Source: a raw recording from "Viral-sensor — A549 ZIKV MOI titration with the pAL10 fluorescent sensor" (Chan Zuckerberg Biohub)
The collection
Live A549 human lung adenocarcinoma cells carrying a fluorescent Zika-virus sensor were filmed on a Dragonfly confocal, in an uninfected control well and wells given Zika virus at MOI 0.2, 1 or 5 (16 fields each). It is part of a viral-sensor timelapse effort; this field was not chosen for what it shows.

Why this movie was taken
It is one field of the MOI 5 well (04), the highest dose. Left, pAL10 fluorescence (white); right, label-free phase of the same field, one plane. From general knowledge, not the record, such sensors are anchored in the endoplasmic reticulum and are designed to move into the nucleus if the viral protease cuts them. 100 frames, 30 min apart, 0 to 49.5 h after the first frame; time since infection is not recorded. 0.412 µm per pixel. Fluorescence is a projection that may not span the whole cell depth, shown with gamma 0.7 and fixed contrast; the brightest parts can saturate. Bleaching, drift and focus are uncorrected. Fields of one well may overlap. There is no nuclear or other second fluorescent marker.

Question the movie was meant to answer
Do the sensor's brightness and location, and the cells' shape and number, change over time at this virus dose, and if so when and in which cells?

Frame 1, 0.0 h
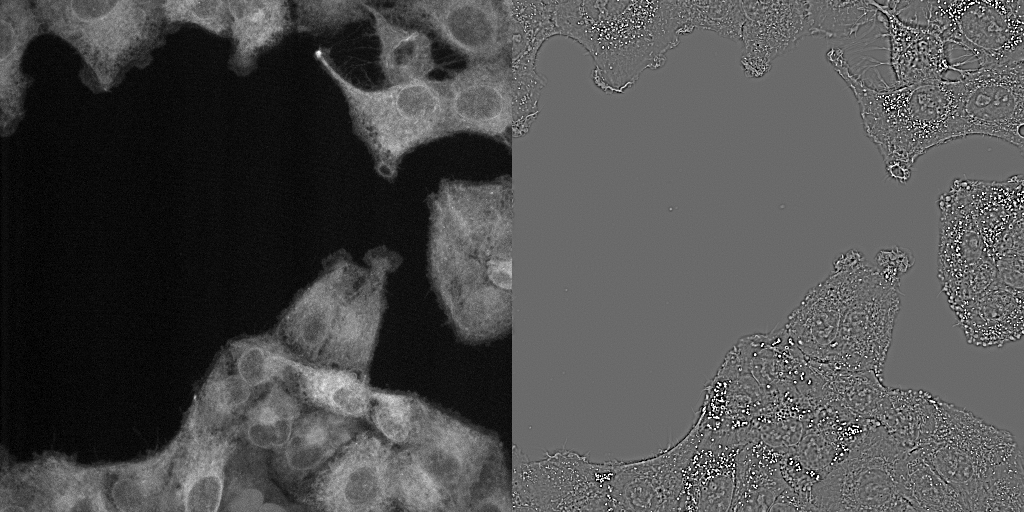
These A549 cells are lung epithelial cells that grow as adherent islands, and each carries pAL10, a sensor that should sit on the endoplasmic reticulum (ER). Zika virus copies its RNA on remodelled ER membranes, and its NS2B-NS3 protease cuts the viral polyprotein there. Sensors of this kind exploit that: cleavage is meant to free the fluorescent part to enter the nucleus, as shown for a similar flavivirus reporter [PMC9640912], so a nucleus brighter than its cytoplasm would report protease activity. The experiment asks whether and when that happens at MOI 5, where most cells should meet virus, and whether cell damage follows.

At this point the sensor looks largely uncut. It fills the cytoplasm with a fine, mesh-like signal and outlines many nuclei with a thin rim, as expected because the nuclear envelope is continuous with the ER, while most nuclear interiors stay dimmer. The exception is a dim area low in the lower island, where two nuclei already outshine their cytoplasm; they could reflect earlier cleavage, or soluble sensor without infection. The haze over other nuclei may be ER above or below them.

The cells look healthy: they are flat and attached, with nucleoli visible in phase and ruffled protrusions reaching into the cell-free gap. One cell trails a long, thin process. Refractile granules, possibly lipid droplets or vesicles, crowd some cells. Early infection cannot be excluded, since the time since virus addition is unknown.

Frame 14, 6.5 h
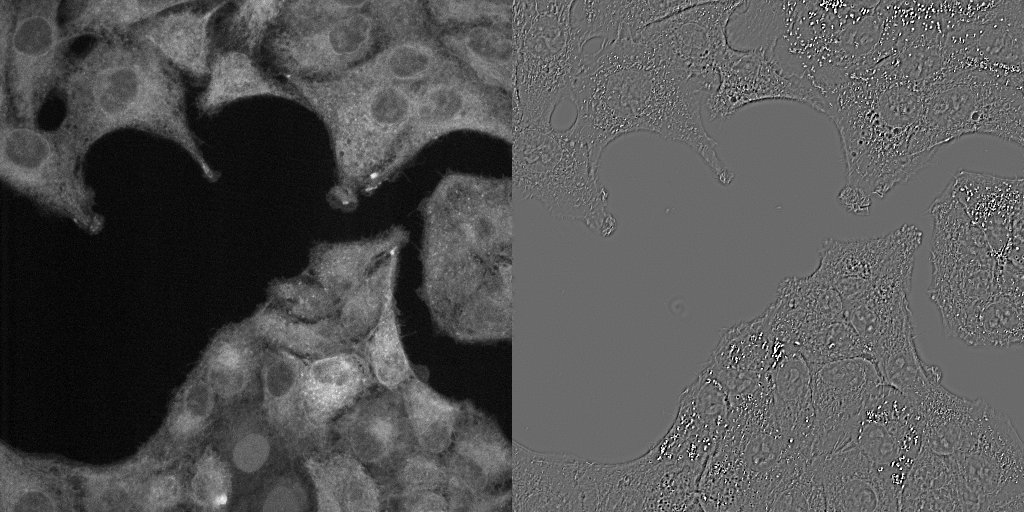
The cells behave like a healthy, dividing and motile epithelium, with no clear sign of new protease activity. The upper sheet has moved into the free space on narrow, ruffle-tipped protrusions, and its margin forms smooth concave arcs between them, probably because contractile actin is pulling between adhesion points. In the lower island, one cell near the tip rounds up at 0.5 h, splits on thin retraction fibres by 1 h and has respread as two daughters by 1.5 to 2 h; another divides there around 4.5 h. Other cells in the sheet and island divide as well, so this rounding is mitosis rather than death.

pAL10 still fills the ER with darker nuclei in most cells. In the dim area low in the island, a nucleus holds steady at about twice its cytoplasm, so whatever freed that sensor is not accelerating.

Near the upper sheet's leading edge, one cell shows round, sensor-free vacuoles from 0.5 to 1 h, perhaps macropinosomes formed by ruffling; virus-induced vacuolation is possible but unproven.

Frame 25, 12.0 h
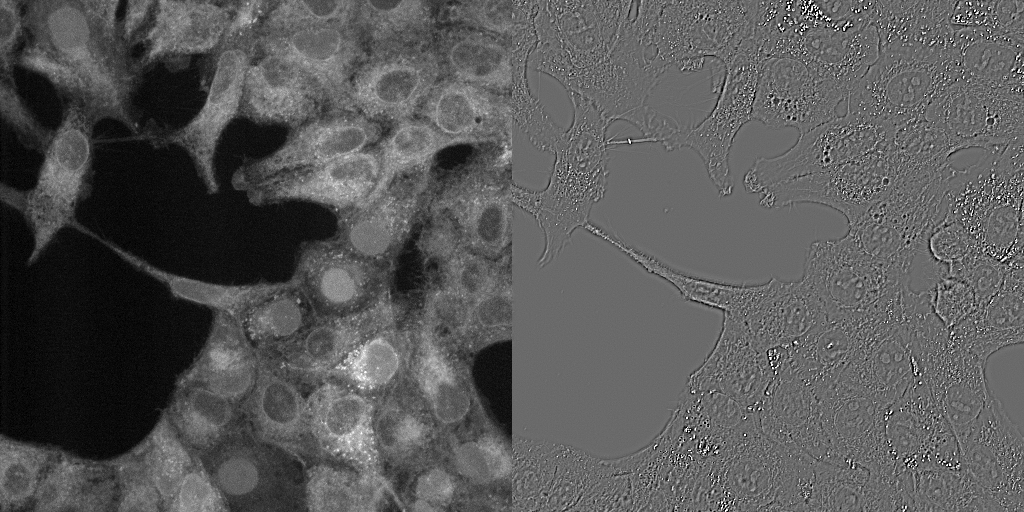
The first convincing sign of viral protease activity now appears, and it comes cell by cell. At the lower island's tip, one nucleus about matches its cytoplasm at 8.5 h, exceeds it by 9 h and reaches about 2.5 times it by 12 h while the surrounding ER signal dims. That redistribution, with no rounding seen meanwhile, fits NS2B-NS3 cutting pAL10 and the freed part entering the nucleus. Adjacent tip cells follow by 11 to 12 h, and an upper-sheet nucleus also fills. Many neighbours keep dark nuclei, probably because entry or replication timing differs. Uninfected fields filmed in the same way show no such accumulation of filled nuclei, so virus-independent release is unlikely. The dim cell low in the island barely changes, so its earlier nuclear signal is still unexplained.

The cells also proliferate. Two leading cells round up on retraction fibres at 9 and 10 h and each splits into two within 30 minutes; one daughter of the first stretches out and crosses the gap onto the island. The vacuolated cell divides between 10.5 and 11 h, which weakens a toxic reading of its vacuoles. The sheet and island have joined.

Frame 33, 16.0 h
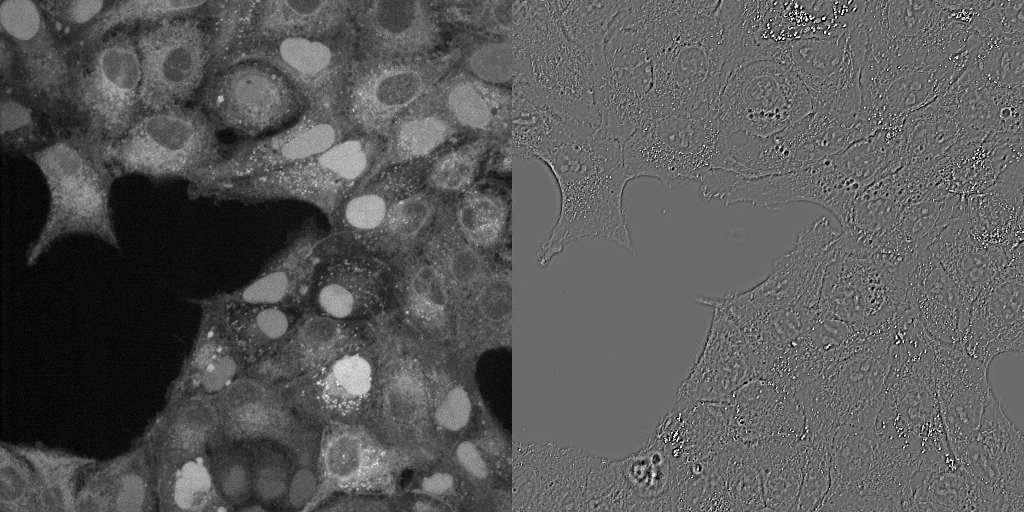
Sensor release has spread from a few cells to many, as expected if NS2B-NS3 is accumulating in successive cells. At the upper sheet's edge, the two daughters of the vacuolated cell have rimmed nuclei at 12 h, match their cytoplasm by about 13 to 14.5 h and are 1.6 to 2 times brighter by 16 h. Sisters releasing within about an hour of each other suggests that they inherited one infection. Their mesh-like ER signal fades to puncta, possibly uncut sensor in aggregates or lysosomes. The cell that crossed the gap retracts its tail to a thread, then fills its nucleus while staying attached. A rounder sheet cell reaches nuclear-cytoplasmic parity by 15.5 h, while several neighbours keep dark nuclei, so timing remains cell-specific.

The first death also occurs. On the island's margin, a granule-rich cell whose rimmed nucleus is only near parity at 13 h loses its sensor signal and becomes a cluster of blebs by 13.5 h, an abrupt course resembling apoptosis; without strong nuclear filling, the virus's role is uncertain. Wider damage has not followed: the sheet closes its small gaps.

The dim cell low in the island appears to divide between 14 and 15.5 h, leaving two nuclei that again outshine their cytoplasm. This favours soluble, nuclear-importing sensor there, but not its cause.

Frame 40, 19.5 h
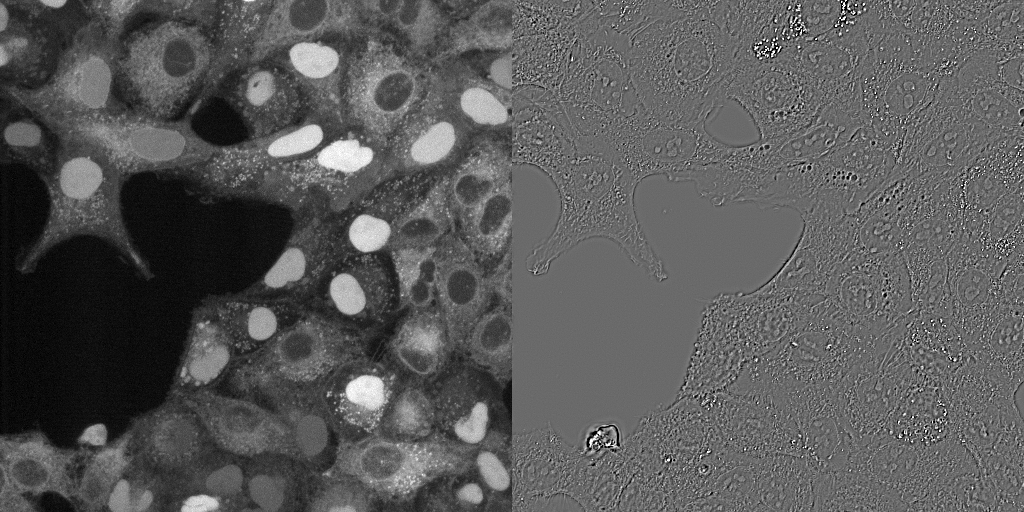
More cells now release the sensor, probably as NS2B-NS3 activity builds in each on its own schedule. In the two-pronged leading cell of the upper sheet, the nucleus passes its cytoplasm by about 17 to 18 h and is much brighter by 19.5 h, while its prongs stay attached. Two neighbours behind it approach parity, one still rimmed by ER. The rounder sheet cell fills its nucleus too, leaving a dark spot, probably a nucleolus. Several cells to the island's right keep dark nuclei.

One island cell without an evident nuclear signal divides between 17 and 18 h. Its daughters respread, and one has a dark, rimmed nucleus by 19.5 h, as expected of uncut sensor. Nuclei become lobed or pinched in both sensor-released and unreleased cells, so crowding could explain that better than virus damage.

A small gap opens in the upper sheet, probably through traction. The corpse on the island's margin slips off the cells onto the free surface and appears compact and sensor-bright by 18.5 to 19.5 h, so it had retained sensor that lay outside the imaged depth or was diluted among its blebs.

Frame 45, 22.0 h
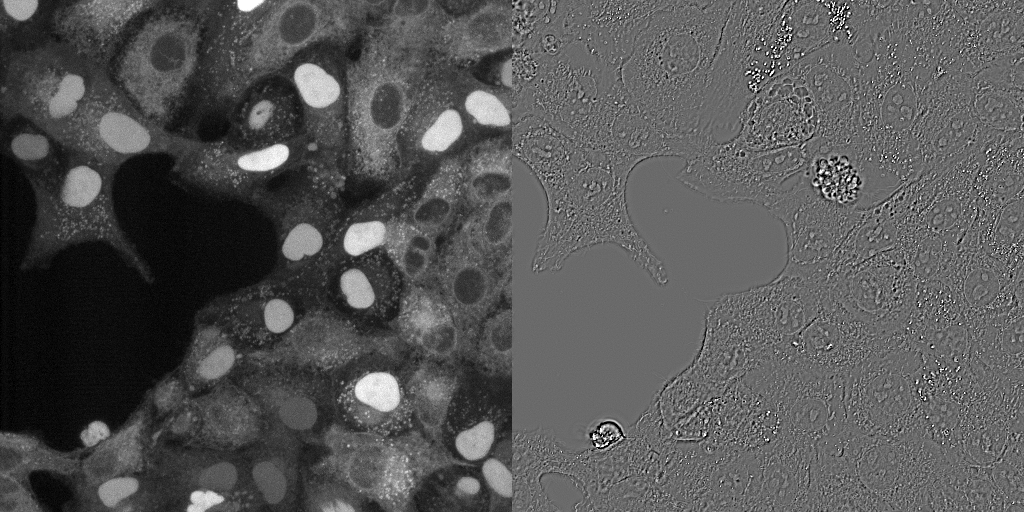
One upper-sheet cell with strongly released sensor now dies, the first death here that can be followed from a fully filled nucleus. Its lobed, very bright nucleus holds through 21 h, shrinks and segments at 21.5 h as the cell breaks into blebs, and by 22 h only a compact bleb cluster remains, with the bright nuclear signal gone. That rapid collapse resembles apoptosis. The lost signal could mean leakage or a corpse lifted out of the imaged depth. Infection is a plausible cause, but the dead cell's own sister, born with it at 11 h and filled almost in step, stays attached beside it with an equally bright nucleus. Shared origin and similar release therefore do not fix the time of death.

The rounder sheet cell beside it takes a different course: clear vacuoles surround its small, sensor-filled nucleus from about 20 h and enlarge, perhaps swollen ER or endosomes.

The two cells behind the pronged leader now clearly pass parity, so release is still spreading. Several right-hand cells keep dark nuclei, and a cell at the island margin without a bright nucleus rounds up, divides by 21 h and respreads, so proliferation continues alongside damage.

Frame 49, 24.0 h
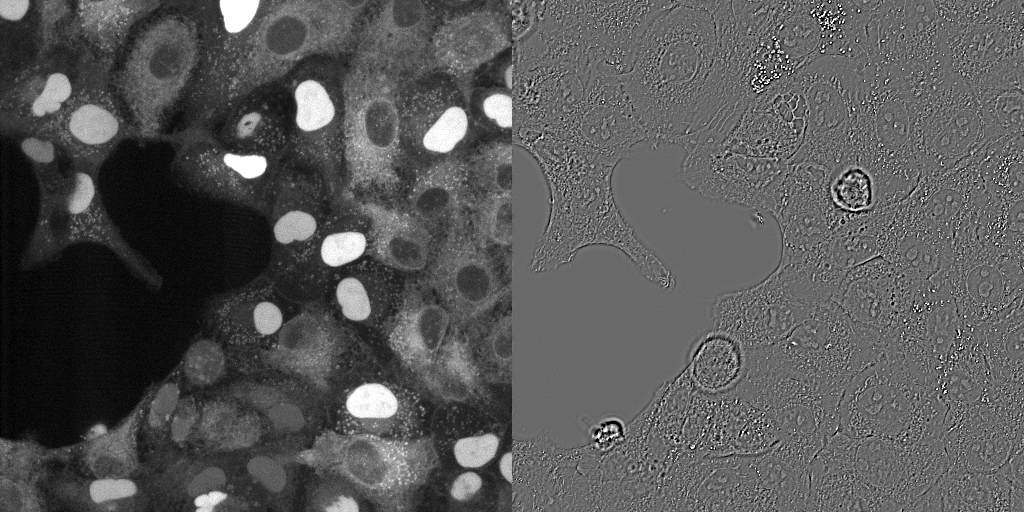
Over these two hours the cells mainly divide and remodel, with little conspicuous new nuclear filling. The quieter exception is the pair of daughters born by 21 h at the island margin, whose small, smooth nuclei are by 24 h about 1.6 times brighter than their surroundings, so release still spreads there. An island cell without a bright nucleus rounds up at 22.5 h, has split by 23 h and respreads by 23.5 h. Its margin neighbour had a nucleus brighter than its cytoplasm, then rounds by 24 h and its sensor spreads evenly through the cell. That fits nuclear-envelope breakdown on entering mitosis, so released sensor may not block division, though early death is possible until it divides.

The pronged cell's nucleus is abruptly dented from one side at 23.5 to 24 h by a rounded, sensor-poor zone, and its bright profile halves. Something inside the cell is pressing on it, perhaps a vacuole or a replication compartment, since no neighbour lies on that side.

The dead cell's blebs have merged into one compact round body by 23.5 h, as when an uncleared apoptotic corpse loses membrane integrity. In the vacuolated cell, vacuoles collect into fewer, larger compartments, probably by fusion, while its nucleus narrows.

Two lobed, sensor-dark nuclei on the right become smoother ovals, so that deformation is reversible, which supports mechanical squeezing over damage.

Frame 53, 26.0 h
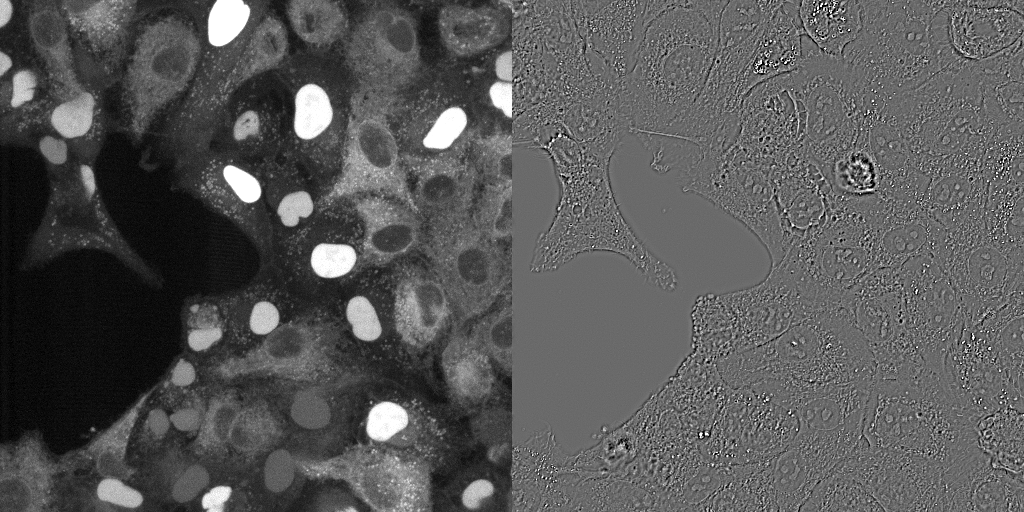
The released sensor does not block mitosis. The margin cell that rounded with a bright nucleus splits by 24.5 h and respreads by 25 h. By 25.5 to 26 h, two nuclei outshine their cytoplasm again, as expected when daughter nuclei re-form and import soluble sensor; this resolves my doubt about early death. A sensor-dark, granule-rich upper-sheet cell shows an irregular, sensor-free patch at 25.5 h, probably condensed chromosomes, and becomes two cells by 26 h, each carrying granules.

The two young margin daughters strengthen their nuclear signal to at least twice their dimming surroundings, so release spreads slowly. Some bright nuclei deform strongly. In the pronged cell the nucleus is pushed into a thin crescent, its bright profile falling from about 150 to 20 µm² between 23 and 25 h while the cell stays spread. In the island one very bright nucleus goes from flat-sided to kidney-shaped around a smooth, moderately sensor-positive zone. In other work, Zika virus assembles ER-rich replication compartments beside the nucleus, surrounded by microtubule cages [PMC13517270], so such a compartment could be pressing here, although crowding or a vacuole remains possible.

In the vacuolated cell, the honeycomb of vacuoles gives way to arcs around a broader nucleus, so swelling has not yet killed it. The corpse nearby becomes ragged and loses contrast.

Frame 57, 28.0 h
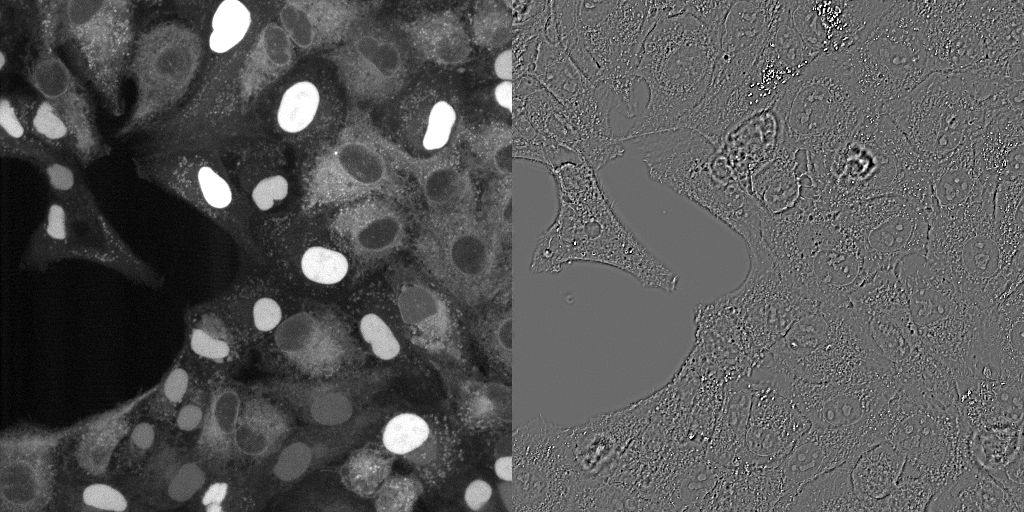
The vacuolated upper-sheet cell now dies, more slowly than its apoptosis-like neighbour. Its sensor-filled nucleus shrinks and hollows through 27 h and loses its signal by 27.5 h, while vacuoles still show in phase. By 28 h the cell has contracted into a dense, rough-surfaced body. Losing soluble sensor before contracting suggests that its membranes became leaky, though focus could contribute. In other work, Zika virus can cause vacuolating, paraptosis-like death from ER-derived vacuoles [PMC6971992]; that fits here, but the vacuoles' origin is unmarked. The neighbour with the notched nucleus survives.

The pronged cell's squeezed nucleus appears as slivers on both sides of a dark, rounded compartment at 26.5 to 27 h, then gathers on one side by 28 h, so it is being displaced around something rather than broken up. The island's kidney-shaped nucleus rounds out again.

Sensor release still spreads. Right of the island, a previously mottled, dim nucleus becomes smooth and evenly filled from 27 h, exceeding the thin cytoplasm on one side but not its dense ER patch, so this is probably early cleavage.

A low island cell with a dark nucleus rounds up by 27.5 h around a sensor-free bar, probably the metaphase plate, then forms two daughters by 28 h. Uncut cells thus keep dividing beside dying ones.

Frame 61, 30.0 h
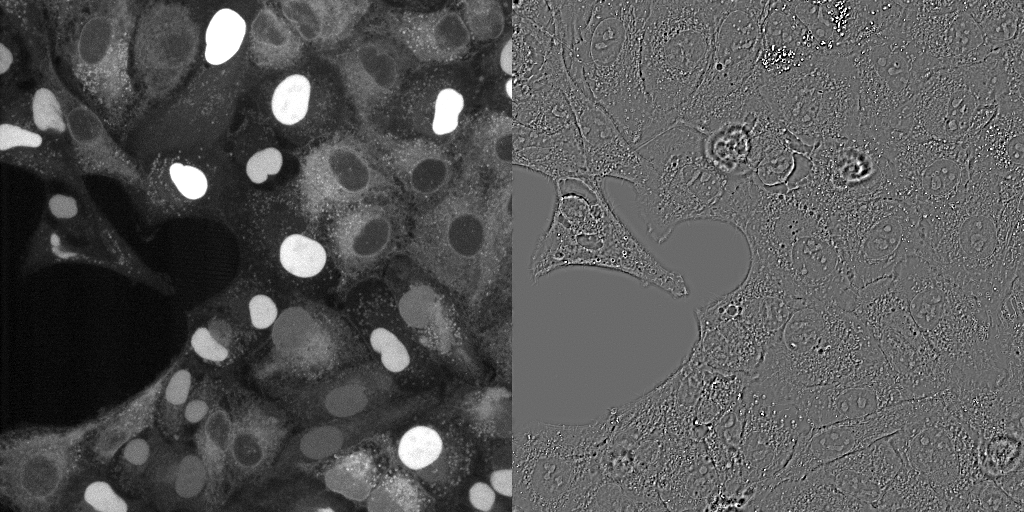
Viral protease release is still spreading while some cells that released sensor earlier deteriorate. The right-hand nucleus that I called early cleavage brightens further, and a central island nucleus, darker than its ER at 28 h, fills evenly to parity or slightly above by 30 h. Both fit continuing NS2B-NS3 cleavage.

Low in the island, a cell with a bright, lobed nucleus dies quickly: by 28.5 h its sensor is reduced to small round bodies over a cluster of blebs, and soon mostly disappears. This again resembles apoptosis. In the pronged cell, the clear compartments that already show as rounded outlines in phase enlarge from 28.5 h, and the regathered nucleus is notched, then reduced to a ragged, dimming crescent by 29.5 to 30 h. The compartments probably compress it, although nuclear collapse is also possible; the cell remains attached.

Strong release does not stop movement: the upper-sheet edge cell broadens its front and carries its very bright, now constricted nucleus toward the gap.

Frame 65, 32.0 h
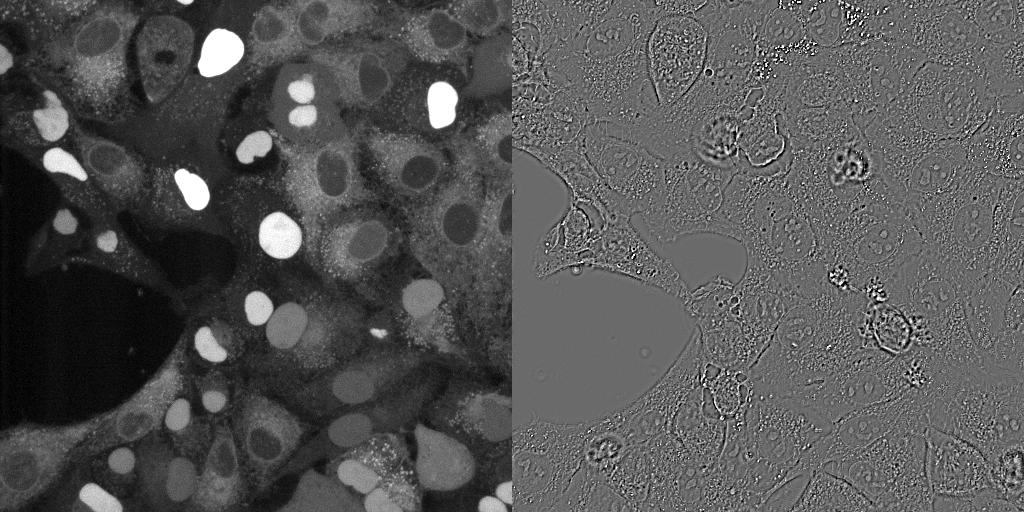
Cells with strongly released sensor now take opposite courses, so cleavage alone does not set a cell's fate. In the upper sheet, one very bright nucleus gives way by 30.5 h to sensor spread through a rounding cell. Two daughters form by 31.5 h, and their nuclei re-concentrate the sensor by 32 h, as expected of nuclear import. Low in the island, the cell whose very bright nucleus had been kidney-shaped at 26 h disperses its sensor by 32 h, probably entering mitosis, so its indentation neither persisted nor killed it. By contrast, a neighbouring island cell with a bean-shaped, filled nucleus that had hardly changed for hours blebs abruptly at 31 h and loses nearly all its signal, again resembling apoptosis.

The central island nucleus now clearly outshines its dimming ER, and a nucleus right of the island approaches parity, so cleavage probably continues spreading. An uncut upper-sheet cell rounds around a sensor-free bar, probably a metaphase plate.

In the pronged cell, the ragged nuclear crescent becomes a small, compact body, which could be an extreme of compression or a collapsing nucleus. Its prong reaches the island.

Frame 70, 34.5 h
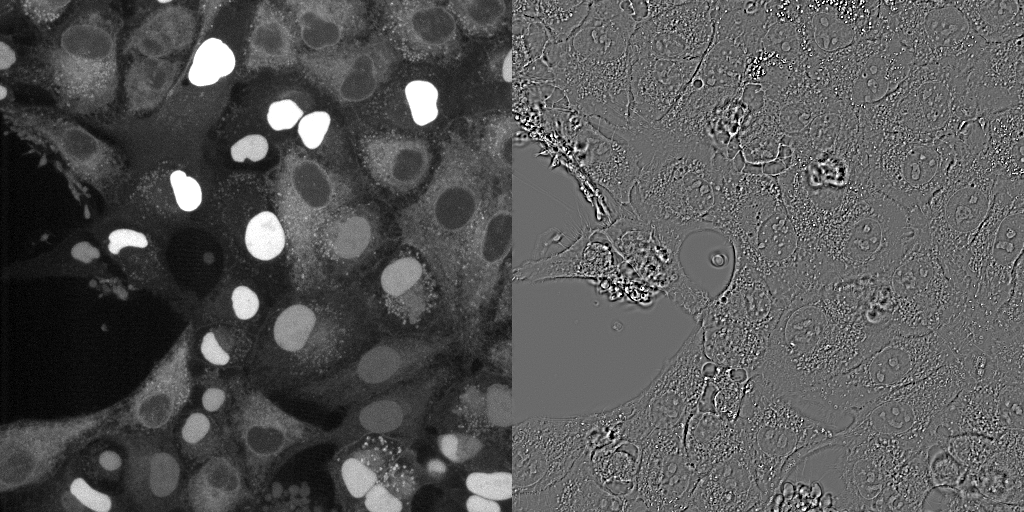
Death now removes sensor-released cells from the sheet's free edge, while a survivor moves into the space. The cell with a lobed, bright nucleus at the upper sheet's margin collapses into blebs by 32.5 h, and the blebs are later drawn into strands along the edge. In the pronged area, the compact nuclear body loses its signal and blebs erupt by 33 h, so it probably marked nuclear collapse after the long squeezing. The companion nucleus survives, suggesting two cells. Their bridge to the island breaks, then the very bright edge cell migrates in and largely restores it by 34.5 h.

Sensor release still spreads: a right-hand nucleus near parity at 32 h now outshines its ER. The sensor-bright daughters reconcentrate signal as they separate. The uncut metaphase cell has split by 32.5 h, and its daughters respread. The bright island cell that dispersed its sensor at 32 h stays round until 33.5 h, elongates at 34 h and is two cells by 34.5 h, with sensor already returning to their nuclei. That takes about 2.5 h, against about 1 h for the bright sheet cell, so its mitosis may be delayed. Nearby, a cell with diffuse sensor blebs by 34.5 h, opening a gap.

